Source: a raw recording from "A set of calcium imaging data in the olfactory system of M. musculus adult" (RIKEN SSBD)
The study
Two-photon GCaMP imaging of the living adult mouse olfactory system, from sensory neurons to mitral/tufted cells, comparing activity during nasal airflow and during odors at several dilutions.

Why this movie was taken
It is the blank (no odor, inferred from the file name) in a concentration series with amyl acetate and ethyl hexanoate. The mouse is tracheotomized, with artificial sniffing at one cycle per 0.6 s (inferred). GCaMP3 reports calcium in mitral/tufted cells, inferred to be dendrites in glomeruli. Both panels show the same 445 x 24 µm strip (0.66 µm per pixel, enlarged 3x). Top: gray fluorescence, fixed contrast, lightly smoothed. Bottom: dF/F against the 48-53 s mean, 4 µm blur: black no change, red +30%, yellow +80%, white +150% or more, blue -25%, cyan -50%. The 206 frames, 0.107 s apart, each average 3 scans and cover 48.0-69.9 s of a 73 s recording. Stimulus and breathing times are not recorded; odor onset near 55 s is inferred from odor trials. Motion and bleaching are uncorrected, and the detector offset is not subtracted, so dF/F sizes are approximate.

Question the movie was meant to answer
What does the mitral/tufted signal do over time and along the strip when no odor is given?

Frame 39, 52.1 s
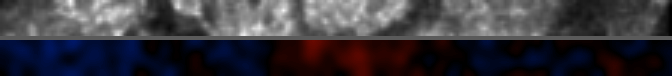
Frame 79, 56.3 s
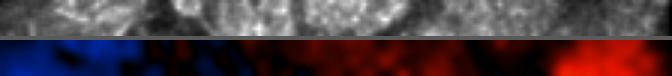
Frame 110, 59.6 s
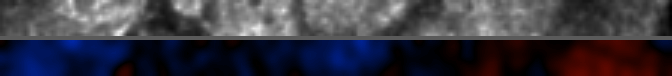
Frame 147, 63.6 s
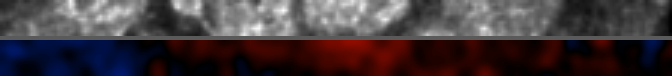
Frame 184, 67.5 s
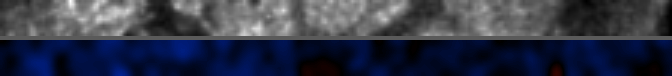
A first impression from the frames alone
One glomerular domain gives a sniff-paced calcium response lasting about 6 s in a no-odor trial. Seen: the kymograph through this domain is near baseline until about 55 s. It then shows a small pulse, a jump over the next one or two cycles, and a train of pulses about 0.6 s apart on a raised floor, ending within about two cycles near 61 s. The domain stands out at 56.3, 57.3, 58.6 and 60.5 s while most of the strip only cycles around its mean. Established: glomeruli collect axons of one receptor type, and receptor neurons can be mechanically sensitive. Inference: one receptor type is driven by something the blank delivers, such as a flow or pressure step, carrier air or a contaminant. The sharp end looks like withdrawal of that input. The 'no odor' condition is therefore not silent, and responses here need a separate baseline.

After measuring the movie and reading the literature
A "no odor" trial still drives one glomerulus
In one trial labelled as having no odor, a patch of the mouse smell center was raised on all ten artificial sniffs over about six seconds, close to when odor was delivered in other trials, so the blank probably carried a weak stimulus whose nature is unknown.

A blank should be silent. The two tests that would settle why this one is not, a second blank and a valve or flow record, are unavailable, so the cause stays open.

What is seen is solid for one domain in one trial. At the right end of the strip a dim region about 60 µm wide rises on 10 of 10 sniff cycles between 55.5 and 60.9 s, each above all 25 cycles outside that time. Mean dF/F is +14.5%, with pulses 0.6 s apart. Raw fluorescence shows it too, and the right end does not move or saturate. Depth motion is unmeasured, but neighboring domains do not step with it.

It is not the only change. A small domain at 412-448 px rises 5%, and the left domain falls 7-8%. Both begin 0.4-1 s later, and the left drop overlaps ordinary fluctuations sniff by sniff and accompanies a small image shift there. I treat the left drop as probable, not certain.

The timing resembles odor delivery. Odor responses in four of four trials leave baseline at 54.8-55.3 s and most end near 61.0-61.4 s; the blank response runs from 55.3 to 61.0 s. That supports the first reader's idea that the blank delivers something. 'One receptor type' is not shown.

Carry-over of the two test odors fits poorly: their strongest domains are flat or suppressed, their maps explain 5% of the blank map, and the right domain does not grow with dose. Solvent or tubing vapor and a local flow or pressure effect remain. Evidence on flow is mixed: sniff-locked amplitude rises in two other domains and falls in the left one, yet a strong sniff-follower at 310-400 px hardly changes.

One further measurement is suggestive. In the blank the domain's pulses double while keeping their sniff phase; in four of four odor trials the same region advances by 49-85 deg and returns. But the odor-trial signal there is no brighter than its surround, another domain also advances, and there is only one blank.

The nearest paper I opened, PMC6768483, shows clean air and vacuum activating a subset of lateral-bulb glomeruli. PMC6597857 finds sparse clean-air excitation and suppression in output cells. PMC3027679 saw no response to blanks. What is left is one more instance, in M/T signal, of unknown cause; the likely source paper could not be read. In practice, this series should be read against its blank. Repeated blanks with logged valve and flow, an empty vial and solvent alone would decide.

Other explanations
(1) Flow, pressure, humidity or temperature step from the valve, about 35%. For: pulses roughly double in R with phase inside its own null range (-2 deg; null -7 to +12); sniff-locked amplitude also leaves its null range in the 180-295 px (0.049; 0.031-0.042) and 412-448 px domains (0.047; 0.031-0.036) and drops in the left domain (0.038; 0.054-0.065). Against: the 310-400 px domain, a strong follower of each sniff, hardly changes (0.063; 0.064-0.070) and the 460-545 px domain stays at its null limit (0.019; 0.012-0.019). A uniform change of nasal flow is unlikely; a local or receptor-specific one is open.

(2) Trace of amyl acetate or ethyl hexanoate, about 6%. Needs R to be far more sensitive than every strongly driven domain and suppressed at higher dose.

(3) Mislabelled file or another odor, about 5%. Blank status is inferred from a file name; no test available.

(4) Spontaneous event coinciding by chance, about 3%. R has no comparable event in the other 15 s of this movie (25 cycles), but one trial cannot exclude it. The left and 412-448 px changes start 0.4-1 s later than R, which weakens the argument from simultaneity.

(5) Motion, focus or display artefact producing R, about 1%. More likely as a contributor to the left-domain drop.

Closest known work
Nearest: PMC6768483 (passages read). Clean air and vacuum, without odor, activate a subset of receptor-neuron glomeruli in the ventral part of the lateral bulb; the example dorsal glomerulus did not respond. Same: no odor, glomerulus-specific, stimulus-locked. Differs: sensory input, deliberate flow change. Left as new here: one M/T domain in one blank under artificial sniffing, cause unknown.

PMC6597857 (passages read): clean-air inhalation excites 9.5% of superficial tufted cells and suppresses a few cells. Same: sparse responses of both signs. Differs: every inhalation, not a 6 s window.

PMC3027679 (passages read), contrary: never any bulbar response to a blank in rats.

PMC9352350 (passages read): empty and solvent controls; passages do not describe a response to them.

PMC7335155 (passages read): blanks set thresholds; a baseline blank response is a fit parameter.

PMC6397952 (passages read): flows equalized to minimize valve pressure transients.

PMC11908152 (passages read): nothing on blank responses.

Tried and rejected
- My earlier claim that other sniff-following domains do not change amplitude: withdrawn. Three of five others leave their null range clearly (left down; 180-295 and 412-448 px up), one by a hair (310-400 px), one not.
- My earlier claim that three domains change together: narrowed, since the other two start 0.4-1 s after R.
- Carry-over of the test odors: rejected as main cause.
- R-specific repeat in odor trials: not established. Ethyl hexanoate dF in R (0.122, 0.142) is no larger than the larger edge value (0.172, 0.230), and in amyl acetate trials R is below both edges. The half-height test fails for R at amyl acetate 1:300.
- Leak from the 460-545 px neighbor as the R signal in odor trials: rejected, since after amyl acetate 1:300 it stays at dF +0.856 while R is about -0.025. Other leaks not excluded.
- Insensitive phase measure: injected -60, -30, +30 deg recovered as -60, -28, +29.
- First motion script failed, rerun in a check. Mouse2_16 is not available.

